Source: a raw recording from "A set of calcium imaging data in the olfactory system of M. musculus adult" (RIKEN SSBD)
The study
The authors use in vivo two-photon GCaMP imaging in adult mice to compare activity during nasal airflow and during odors, in olfactory sensory neuron (OSN) cell bodies, in their axon terminals in olfactory bulb glomeruli, and in mitral/tufted cells.

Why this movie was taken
It is trial 1 at airflow rate 200 (probably mL/min) in field anterior2, one of a series of repeated trials at rates 100, 200 and 300. It images OSN axon terminals in glomeruli, labelled with GCaMP (variant not recorded; brighter when calcium rises). Both panels show the same 509 x 509 µm field, 1.99 µm per pixel. Left: fluorescence in gray, fixed contrast, lightly smoothed. Right: dF/F against the mean of 0-9 s, blurred by 4 µm; black no change, red +12%, yellow +32%, white +60% or more, blue -10%, cyan -20%. There are 104 frames, 0.429 s apart, from 0.0 to 44.2 s, each a 3-frame running mean. Stimulus times are not recorded; an onset near 13 s is only inferred from other trials sampled in the series, and the end is unknown. Motion and bleaching are not corrected. Single sniffs cannot be resolved, and fast flicker or banding may be aliasing.

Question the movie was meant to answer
Does calcium in OSN axon terminals change with nasal airflow at this rate, and if so where and when?

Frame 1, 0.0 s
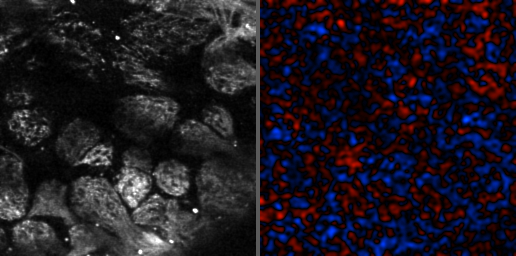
The olfactory sensory neuron (OSN) axons are near rest, before the inferred onset of airflow. They cross the bulb surface in the nerve layer, probably the streaky fibres and converging bundles seen here, and end in glomeruli, the rounded, mesh-textured territories roughly 60-120 µm across. The dark gaps between them probably hold unlabelled juxtaglomerular cells, glia and vessels.

From other work, each glomerulus collects axons of OSNs expressing one odorant receptor. Spikes arriving from the nose open voltage-gated calcium channels in the terminals, triggering glutamate release onto mitral and tufted cells, while local interneurons can damp that calcium entry through GABA-B and D2 receptors. Many OSNs also respond to mechanical pressure through the same cAMP cascade that odors use, so airflow alone could recruit particular glomeruli. The experiment tests this at rate 200.

GCaMP brightness already differs between glomeruli, but this could reflect expression, axon density or depth as much as resting calcium. Against the 0-9 s mean, most terminals show only a fine mosaic of small rises and falls that ignores glomerular borders, so it is mainly noise. One small, bright, mesh-like glomerulus left of centre sits modestly higher as a patch, possibly from spontaneous or breathing-driven input, though one frame cannot establish that.

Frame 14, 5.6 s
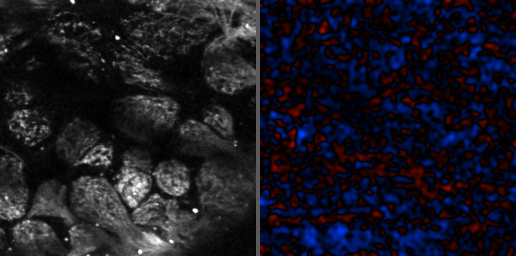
The OSN terminals stay at baseline, with no glomerulus showing a sustained calcium rise. This fits incoming spikes that are sparse or steady before the inferred airflow onset, and it gives the reference for judging a later response.

The fluctuations do have some structure. The small glomerulus at the right, beside a larger neighbour, sits slightly below its mean until about 1.7 s, slightly above it from 2.6 to 4.7 s, then loses the rise. The bright mesh-like glomerulus from the first note loses its raised patch, regains it partly near 2.6 s, and shares a diffuse one with its dim neighbour near 4.7 s. Spontaneous OSN firing or breathing-driven input, sampled too slowly to follow, could produce this, but so could tiny tissue movements.

The lowermost glomeruli rise together near 1.7 s and dip together by 5.6 s, across their borders. Because each glomerulus has its own receptor input, a shared shift points more to movement or focus than to receptor-specific firing.

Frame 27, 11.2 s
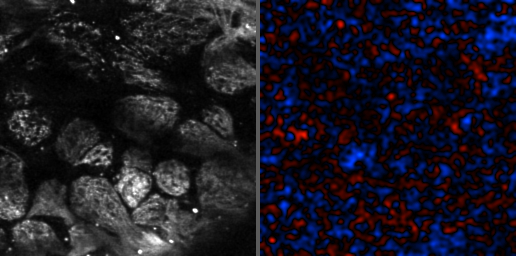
The OSN terminals still show no sustained calcium rise in any glomerulus, as expected before the inferred airflow onset near 13 s.

The most glomerulus-shaped fluctuation is in the small, bright mesh-like one left of centre. It dips to roughly 5% below its mean by 7.3 s, largely recovers by 8.6 s, then dips again by a similar amount from 10.3 to 11.2 s while most neighbours do not. With its earlier raised patches, this suggests that its terminals fluctuate around a resting level, perhaps as spontaneous or breathing-locked OSN input waxes and wanes. Slow sampling of faster breathing signals, or slight focus changes in its coarse mesh, could look the same.

Around 8.6-9.4 s the nerve layer and upper glomeruli brighten weakly together, including the dark gaps, and lose it by 11.2 s. This points to focus or background change rather than receptor-specific input. Paired rises and dips at the edge of the small right-hand glomerulus likewise suggest slight tissue displacement.

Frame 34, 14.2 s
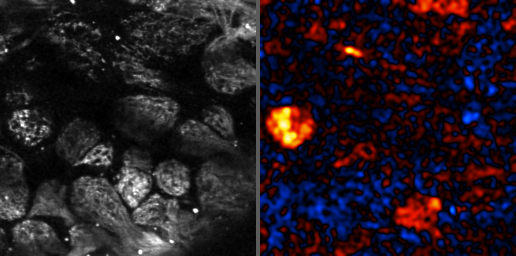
OSN terminals in a few glomeruli are now loading with calcium, probably because the airflow has begun to drive their sensory neurons. The coarse-meshed glomerulus near the left edge is near baseline at 13.3 s, clearly raised at 13.7 s, and about 20% above its mean by 14.2 s, approaching 40% in its brightest parts. The small glomerulus beside the lower axon bundle rises less, about 10%. A patch of terminals or axons at the upper edge joins by 14.2 s at a similar level, and a short streak in the nerve layer brightens from 13.7 s, reaching about 20%.

The rise fills the left glomerulus and stops at its border while its structure stays in place, so calcium entry explains it better than movement. Most neighbours stay near baseline, suggesting that only OSNs expressing certain receptors are recruited. Mechanosensitivity is one possible cause; odor traces in the air or altered breathing are others. Frame averaging blurs the exact onset.

The faint dip across several lower-left glomeruli ignores their borders, so focus or background change is likelier than inhibition.

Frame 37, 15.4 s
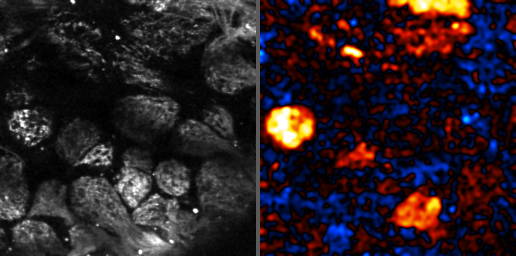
The recruited OSN terminals keep accumulating calcium, and a second, weaker set joins, so the response now looks graded across receptor inputs. The left glomerulus gains most by about 15.0 s, averaging about 40%, with roughly a quarter of it at the display ceiling, so the true mean is higher. It then changes little. The patch at the upper edge climbs more slowly to a similar level, while the glomerulus beside the lower bundle reaches about 15-20%.

The bright, coarse-meshed glomerulus left of centre now holds a rise of roughly 8%, outside the range of its earlier fluctuations. Just below the upper-edge patch, the fine-fibred territory rises by a similar amount, mostly after 14.6 s. The intense nerve-layer streak nears 40% as the left glomerulus fills, so it is probably a fascicle of active axons crossing the focal plane.

Calcium probably builds as continued spiking outpaces clearance, smoothed by GCaMP kinetics and frame averaging. Different airflow sensitivity among OSN types could explain the grading. The persistent small dip at the right-hand glomerulus's edge is probably displacement, but a dim lowermost glomerulus also begins to darken as the others fill, which could be an opposite response.

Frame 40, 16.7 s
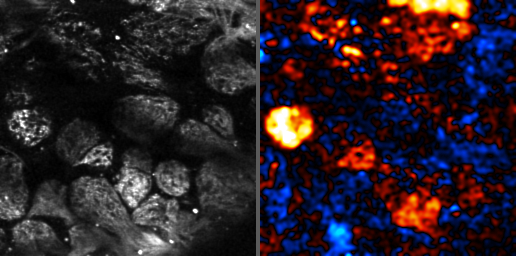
The strongly recruited OSN terminals now hold their calcium near a plateau, while weaker inputs diverge. The left glomerulus and upper-edge patch both average about 40%, and the display ceiling hides some of the left one's rise. Continued spiking probably balances calcium clearance there. The glomerulus beside the lower bundle eases slightly, from about 18% to 15%. Receptor adaptation, falling spike rates or presynaptic inhibition could each do this, though bleaching or a small focus shift could contribute.

The coarse-meshed glomerulus left of centre instead edges up to about 12%, making a slow, weak response likelier than its earlier fluctuations. Scattered spots in the upper-left nerve layer also brighten, probably as active axons, although fine fibres are sensitive to displacement.

The dim lowermost glomerulus now darkens to about 10% below baseline by 16.3 s, within its own border. This is more localized than the earlier shared dip and begins about 1.5 s after the first rises, so reduced resting input or presynaptic inhibition is plausible. Local tissue movement remains an alternative.

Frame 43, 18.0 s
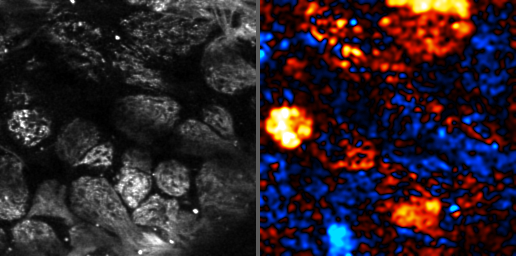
The recruited OSN terminals still hold their calcium, while smaller differences among inputs argue against one shared brightness change. The left glomerulus loses some of its strongest areas but stays near 35-40%, and the upper-edge patch holds a similar level; early adaptation of OSN firing or presynaptic inhibition could explain the slight loss. The fine-fibred territory below that patch creeps up to about 9%, so its input probably builds slowly. The glomerulus beside the lower bundle regains about 17%, so its earlier easing was not a lasting decline. The coarse-meshed glomerulus left of centre slips back to about 10%, a change no larger than its fluctuations before airflow.

The dim lowermost glomerulus darkens further, to about 15% below baseline, and the loss fills its outline. That makes reduced resting input or inhibition more plausible, although a local focus shift could still mimic it. Near the right-hand glomeruli, adjacent rising and falling strips sharpen along borders, which suggests slow tissue displacement rather than a new response.

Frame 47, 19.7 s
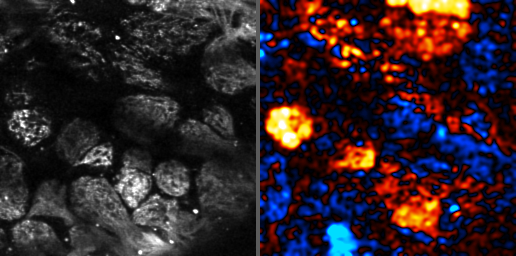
The coarse-meshed glomerulus left of centre now steepens its weak response, so its OSN terminals probably do respond. Their calcium rises from about 11% at 18.5 s to about 20% by 19.3 s, and is still climbing at 19.7 s, when the brightest parts exceed 30%. The rise fills the glomerulus while its mesh stays in place, so stronger OSN firing is likelier than displacement. This second step comes about 5 s after the first responses; it could reflect slower recruitment of less sensitive OSNs, a late odor trace, altered breathing or released presynaptic inhibition.

The bright round glomerulus above the lower bundle also gains about 6%, possibly another late, weak input. The left glomerulus and upper-edge patch stay strongly loaded, so drive probably continues.

The large central glomerulus dips only a few percent in its interior while its upper border brightens. That pairing favours slight displacement over inhibition. The dim lowermost glomerulus is different: it stays nearly 20% below baseline across its whole outline, with its fibres still in place, so a fall in terminal calcium explains it better than movement does.

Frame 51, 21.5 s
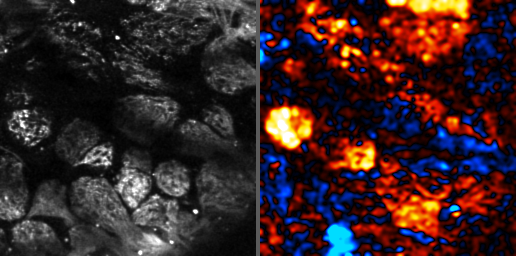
The recruited OSN terminals keep their calcium raised about 8 s after the first responses, so input is probably still arriving rather than decaying from an onset burst. The left glomerulus still averages about 40%, partly capped by the display, and the one beside the lower bundle holds about 20%. The late-strengthening, coarse-meshed glomerulus left of centre climbs to 25-30%, with its brightest parts near 40%, which strengthens the case for a real, slow response. The upper-edge patch eases slightly, though the field cuts it off.

The large, dim territory at lower right gains patchy rises of up to 10% from 20.2 s, possibly weak late input. Its streaks look fibre-like and do not fill it, so displacement remains an alternative. Just beside it, a bright punctum dims above and brightens below, direct evidence of a small tissue shift.

The large central glomerulus's dip shrinks, further weakening inhibition as its explanation. The dim lowermost glomerulus instead holds its loss of nearly 20% steadily, a plateau that parallels the active inputs with the opposite sign.

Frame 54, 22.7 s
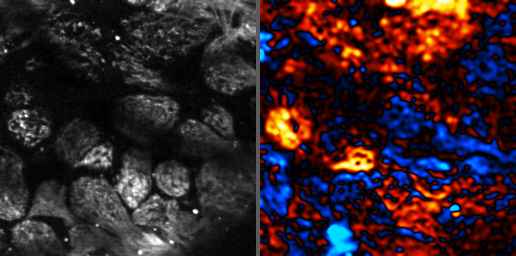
The strongest OSN terminals begin to lose calcium, probably because spiking in their inputs is falling or presynaptic inhibition is growing. The left glomerulus drops from about 40% to about 20%, starting near 21.9 s, with a spot inside returning to baseline or below. The one beside the lower bundle halves, from about 20% to 10%. The upper-edge patch stays near 35%, so the decline is not uniform and does not by itself mark the end of airflow.

Tissue displacement also grows, peaking near 22.3 s at about 1 µm, and distorts these values. Several glomeruli brighten along their lower borders and dim along their upper ones, matching the split bright punctum. The coarse-meshed glomerulus left of centre still holds about 25%, but its intensified lower edge beside a new dim band is probably mostly movement. The same border pattern crosses the bright round glomerulus above the bundle, so its weak late input cannot be judged here.

The dim lowermost glomerulus barely changes during this shift, which argues that its darkening is not simply displacement.

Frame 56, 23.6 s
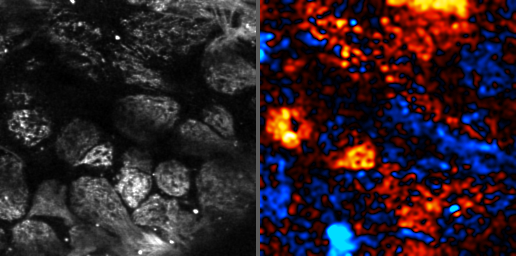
The recruited OSN terminals stay loaded with calcium while tissue displacement partly relaxes, which helps separate the two. The coarse-meshed glomerulus left of centre loses its intensified lower edge and the dim band beneath it. A more even rise of about 20% still fills its interior, so the edge was probably movement and the slow response is probably real.

The left glomerulus does not return to its plateau as the border patterns shrink. It stays near 20%, with a brighter lower spot, so its earlier drop probably includes a true fall in calcium. The glomerulus beside the lower bundle likewise stays near 10%. The upper-edge patch now eases to about 30%, and the fine-fibred territory below it weakens to about 8%. Declining OSN spiking, adaptation or growing presynaptic inhibition could explain this, but the sustained rises suggest that input continues.

A weak dip running from the large central glomerulus to the right-hand pair crosses their borders, favouring residual displacement or focus change over inhibition. The dim lowermost glomerulus keeps its full loss as the tissue returns, so it does not follow the displacement.

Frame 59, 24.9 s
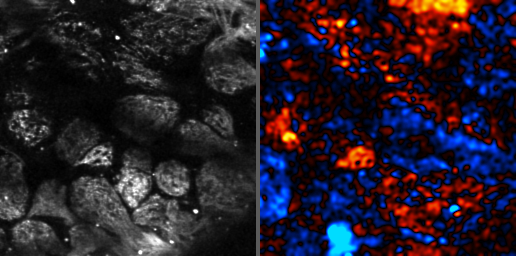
Several OSN inputs are now clearing calcium faster than new spikes supply it. The left glomerulus is little changed at 24.0 s, then falls from about 19% to 8% by 24.9 s, with its right side near baseline and only a lower spot near 30%. The glomerulus beside the lower bundle fades in parallel, from about 10% to 5%, as does the nerve-layer streak. The coarse-meshed glomerulus left of centre eases from about 20% to 14%, and the upper-edge patch stays strongest, near 24%.

The earliest strong responder is therefore fading ahead of the upper-edge patch and the late glomerulus, which suggests receptor-specific adaptation, falling OSN drive or presynaptic inhibition. If airflow has ended, inputs could also be decaying at different rates.

The large glomerulus at the left edge dips about 6% across most of its area, and the large central one by less. Weak dips also appear in neighbours, so a focus change, bleaching or a faint shared drop in resting input is possible, but all are too small to explain the left glomerulus's whole decline.

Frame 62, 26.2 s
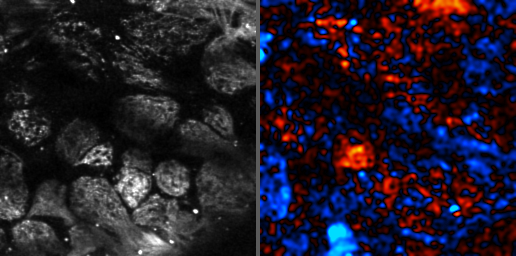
Most recruited OSN terminals are now returning toward resting calcium, while the late-strengthening glomerulus keeps part of its rise. The left glomerulus falls to within about 2% of baseline by 25.7 s, and its bright lower spot fades too. The glomerulus beside the lower bundle and the nerve-layer streak reach baseline with it. The upper-edge patch eases from about 24% to 15%, and the fine-fibred territory below it loses most of its weak rise. Pumps and exchangers probably clear calcium as OSN spiking falls. Decline in several inputs together makes ending airflow more plausible; in some companion trials of this field, rises that have lasted until 24 s also fall steeply in the next 2 s.

The coarse-meshed glomerulus left of centre holds only about 11-13%, under half its peak, so its OSNs probably keep firing at a lower rate or clear more slowly. From 25.7 s its rise spreads past its upper border into the dim neighbour, which suggests displacement or out-of-focus light as well as calcium.

The large upper-right glomerulus shares the weak dips seen in several neighbours, again favouring bleaching or focus drift over selective inhibition. The much deeper dip in the dim lowermost glomerulus has only just begun to ease.

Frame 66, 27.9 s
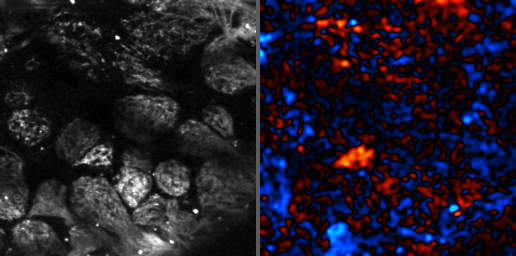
Calcium in the late-strengthening glomerulus now outlasts the rest of the response. The coarse-meshed glomerulus left of centre holds about 12-16%, and from 27.0 s its rise is confined to its own outline as the dim neighbour above returns to baseline. The earlier spread was therefore probably displacement or out-of-focus light, while persistent OSN firing or slow calcium clearance in its terminals better explains what remains.

The left glomerulus loses its last scattered rises, ending near or slightly below baseline by 27.9 s. The upper-edge patch eases further, to about 5%. Input to these terminals has probably fallen close to its resting level, although the end of airflow remains unconfirmed.

The dim lowermost glomerulus recovers at the same time, from about 15% to 9% below baseline. Its loss began shortly after the first rises and eases as they collapse, so it probably tracks the stimulus: resting input or terminal calcium fell during airflow and is now returning. Weak dips in the large upper-right glomerulus and below the right-hand pair also shrink, which bleaching alone would not do; focus drift or a faint version of the same suppression could explain them.

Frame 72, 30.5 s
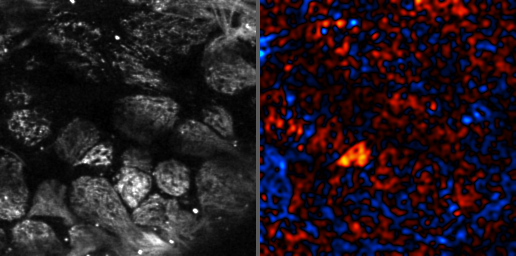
The late-strengthening glomerulus's OSN terminals keep part of their calcium, while the other strong responders stay near rest. Its rise dips to about 8% near 29.2-29.6 s, then climbs to about 12% by 30.5 s within its own outline. Slow clearance alone would give a steady decline, so these OSNs may still fire, whether driven by residual airflow, lingering odor, breathing or spontaneous activity, but the swing is no larger than this glomerulus's fluctuations before airflow.

The dim lowermost glomerulus regains its resting brightness by about 30.5 s. It darkened across its whole outline, held a plateau unrelated to the peak of tissue displacement, and recovered over about 4 s once most active inputs had faded. The same glomerulus darkens and recovers in companion trials of this field at 100, 200 and 300, so a stimulus-linked fall in terminal calcium is likeliest. Reduced tonic OSN firing, presynaptic inhibition or loss of an ambient odor could each cause it; a breathing-linked focus shift is less likely.

The left glomerulus shows scattered rises from about 29.6 s, mixed with dips, too patchy to call renewed recruitment. Weak rises in the large central glomerulus and the late glomerulus's dim neighbour, crossing into the dark gaps, favour focus or background change.

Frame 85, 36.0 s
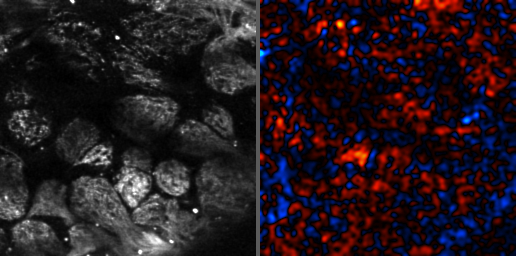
The late-strengthening glomerulus's OSN terminals now lose much of their remaining calcium, probably because their input is subsiding. Its rise averages about 12-14% until 31.3 s, falls to about 8-10% by 32.2 s, and is about 6% by 36.0 s, with only its brightest parts near 15%. The recording repeats one image from about 32.6 to 33.9 s, so the right-sided pattern then is a single noisy sample, and neither steady input nor a real redistribution can be read from it. The slow decline suggests waning OSN firing or slow clearance, although movement in its coarse mesh could alter the pattern.

The left glomerulus's scattered rises shrink to a few spots, so its terminals were not durably recruited again. The upper-edge patch keeps about 5%, perhaps from residual firing or focus drift.

The large glomerulus at the left edge loses its broad dip by 32.2 s, leaving a strip along its right border that later lengthens. That edge pattern favours displacement over inhibition. Weak brightening of a few percent across the lower glomeruli by 36.0 s ignores their borders, again suggesting focus change.

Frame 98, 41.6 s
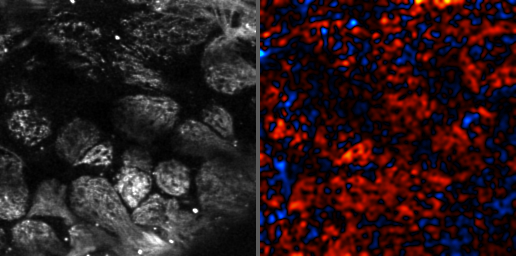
The late-strengthening glomerulus's OSN terminals keep only a small excess of calcium more than 20 s after their slow rise. Their rise fluctuates between about 4% and 8% through 39.0 s, slightly stronger in the right half, then stays near 5-6% by 40.3-41.6 s. Over the same time neighbouring glomeruli drift up from about 2% to 4%, so the part specific to this glomerulus shrinks to about 2%. Low-rate OSN firing may continue there, but most of the remainder could be the shared brightness shift.

That shift spreads from about 39.0 s across the lower glomeruli, the large central one and the upper right. Because it ignores receptor-specific borders, slow focus drift is likelier than new recruitment, though a broad change in breathing-driven input cannot be excluded. It can also account for the left glomerulus's patchy rise of about 3% and for the upper-edge patch staying near 6-7%.

The dip along the left-edge glomerulus's right border persists beside a brightening neighbour, again favouring displacement. The small right-hand glomerulus dips slightly near 36.9 s and recovers by 39.0 s, too weakly to establish inhibition.

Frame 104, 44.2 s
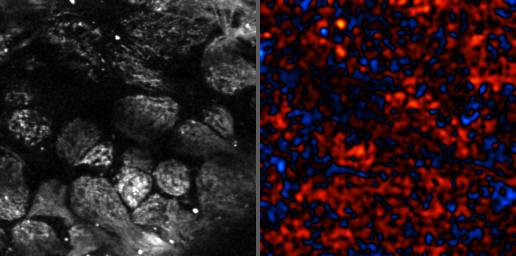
The late-strengthening glomerulus's OSN terminals end the movie only slightly above baseline. Their rise averages about 6-7%, against about 4% in neighbouring glomeruli, and spreads from an oblique strip through more of the mesh by 43.8-44.2 s. A thin dip develops just below its border, so slight displacement probably contributes, and lasting input cannot be separated from it. The left glomerulus is within about 2% of baseline and the upper-edge patch stays near 6%. Neither was lastingly recruited again.

The weak shared rise persists across the lower and upper-right glomeruli, favouring focus drift over a new response. Paired bright and dim spots in the upper-left nerve layer likewise fit shifting fibres.

Overall, calcium rises in a few glomeruli near the inferred airflow onset: two strongly and early, others weakly or late, while one dim lowermost glomerulus falls reversibly and most stay near baseline. That suggests receptor-specific recruitment and suppression. Companion trials of this field repeat the pattern, but none of them can separate airflow from odor traces or altered breathing.

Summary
OSNs expressing the same receptor send their axons to shared glomeruli, where spikes admit calcium into the terminals and trigger glutamate release. Until about 13.3 s, terminals fluctuated around baseline. From 13.7 s, a coarse-meshed glomerulus near the left edge loaded with calcium, averaging about 40% by 15.0 s, with part of it beyond the display ceiling. A patch at the upper edge reached a similar level by about 16 s, and the glomerulus beside the lower axon bundle rose about 15-20%. The glomerulus left of centre rose about 10% at first, then to 25-30% by 20-21 s. One dim lowermost glomerulus did the opposite, falling nearly 20% below baseline from about 15 s. Plateaus lasting seconds imply continued input.

From 22 s the left and lower-bundle glomeruli declined, reaching baseline by about 26 s, and most of the upper-edge rise was gone by 28-29 s. The lowermost glomerulus recovered by 30.5 s. The glomerulus left of centre kept about 12% until 31 s and ended barely above its neighbours. Falling OSN spiking probably let pumps and exchangers clear the calcium, with adaptation or presynaptic inhibition possibly contributing. Displacement peaked near 22.3 s at about 1 µm, a diffuse late brightening probably reflects focus drift, and the recording repeats one image from 32.6 to 33.9 s.

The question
Yes for timing and place, not for cause. Calcium changes in OSN terminals of a few glomeruli, starting at 13.7 s, close to the inferred onset. The 14.2 and 15.4 s frames show this best: the rises fill particular glomeruli while most neighbours stay near baseline. The 19.3-19.7 s frames show the delayed strengthening left of centre, and 25.7-27.9 s show most of the response gone.

Two companion trials at 200 show the same responding glomeruli and onset, so the map is reproducible. In single trials at 100 and 300, the glomeruli left of centre and beside the lower bundle respond less and more, respectively. Onset is still inferred, the end is unknown, and no trial without airflow was available, so odor traces or altered breathing remain possible. Weak rises and dips of a few percent are uncertain because of uncorrected movement.

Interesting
1. The glomerulus left of centre strengthens about 5 s after the first responders and outlasts them. It reaches only about 10% in a trial at rate 100 but about 50% in one at 300, where part of its rise lasts to the end, so its OSNs may be less sensitive and adapt slowly. I am fairly confident of the rise, not of its tail here after 36 s. Motion-corrected traces across more repeats and rates, with filtered air and recorded breathing, would test this.

2. The dim lowermost glomerulus loses nearly 20% of its brightness, beginning about 1.5 s after the first rises and recovering after most of them collapse. This repeats in all four companion trials compared and fills its own outline, so I am fairly confident it is a stimulus-linked fall in terminal calcium. Basal glomerular activity depends partly on ongoing OSN spiking [PMC13116878], so there is resting input to lose. Imaging OSN cell bodies of the same receptor type, and blocking GABA-B and D2 receptors in the bulb, could separate reduced firing from presynaptic inhibition.

3. A nerve-layer streak brightens from 13.7 s, holds 20-40% and fades by 25-26 s, much like the left glomerulus, and it does so in every companion trial compared. It is probably an active fascicle, with moderate confidence; which glomerulus it feeds is unknown. Volumetric imaging with a calcium-insensitive label could trace its target.

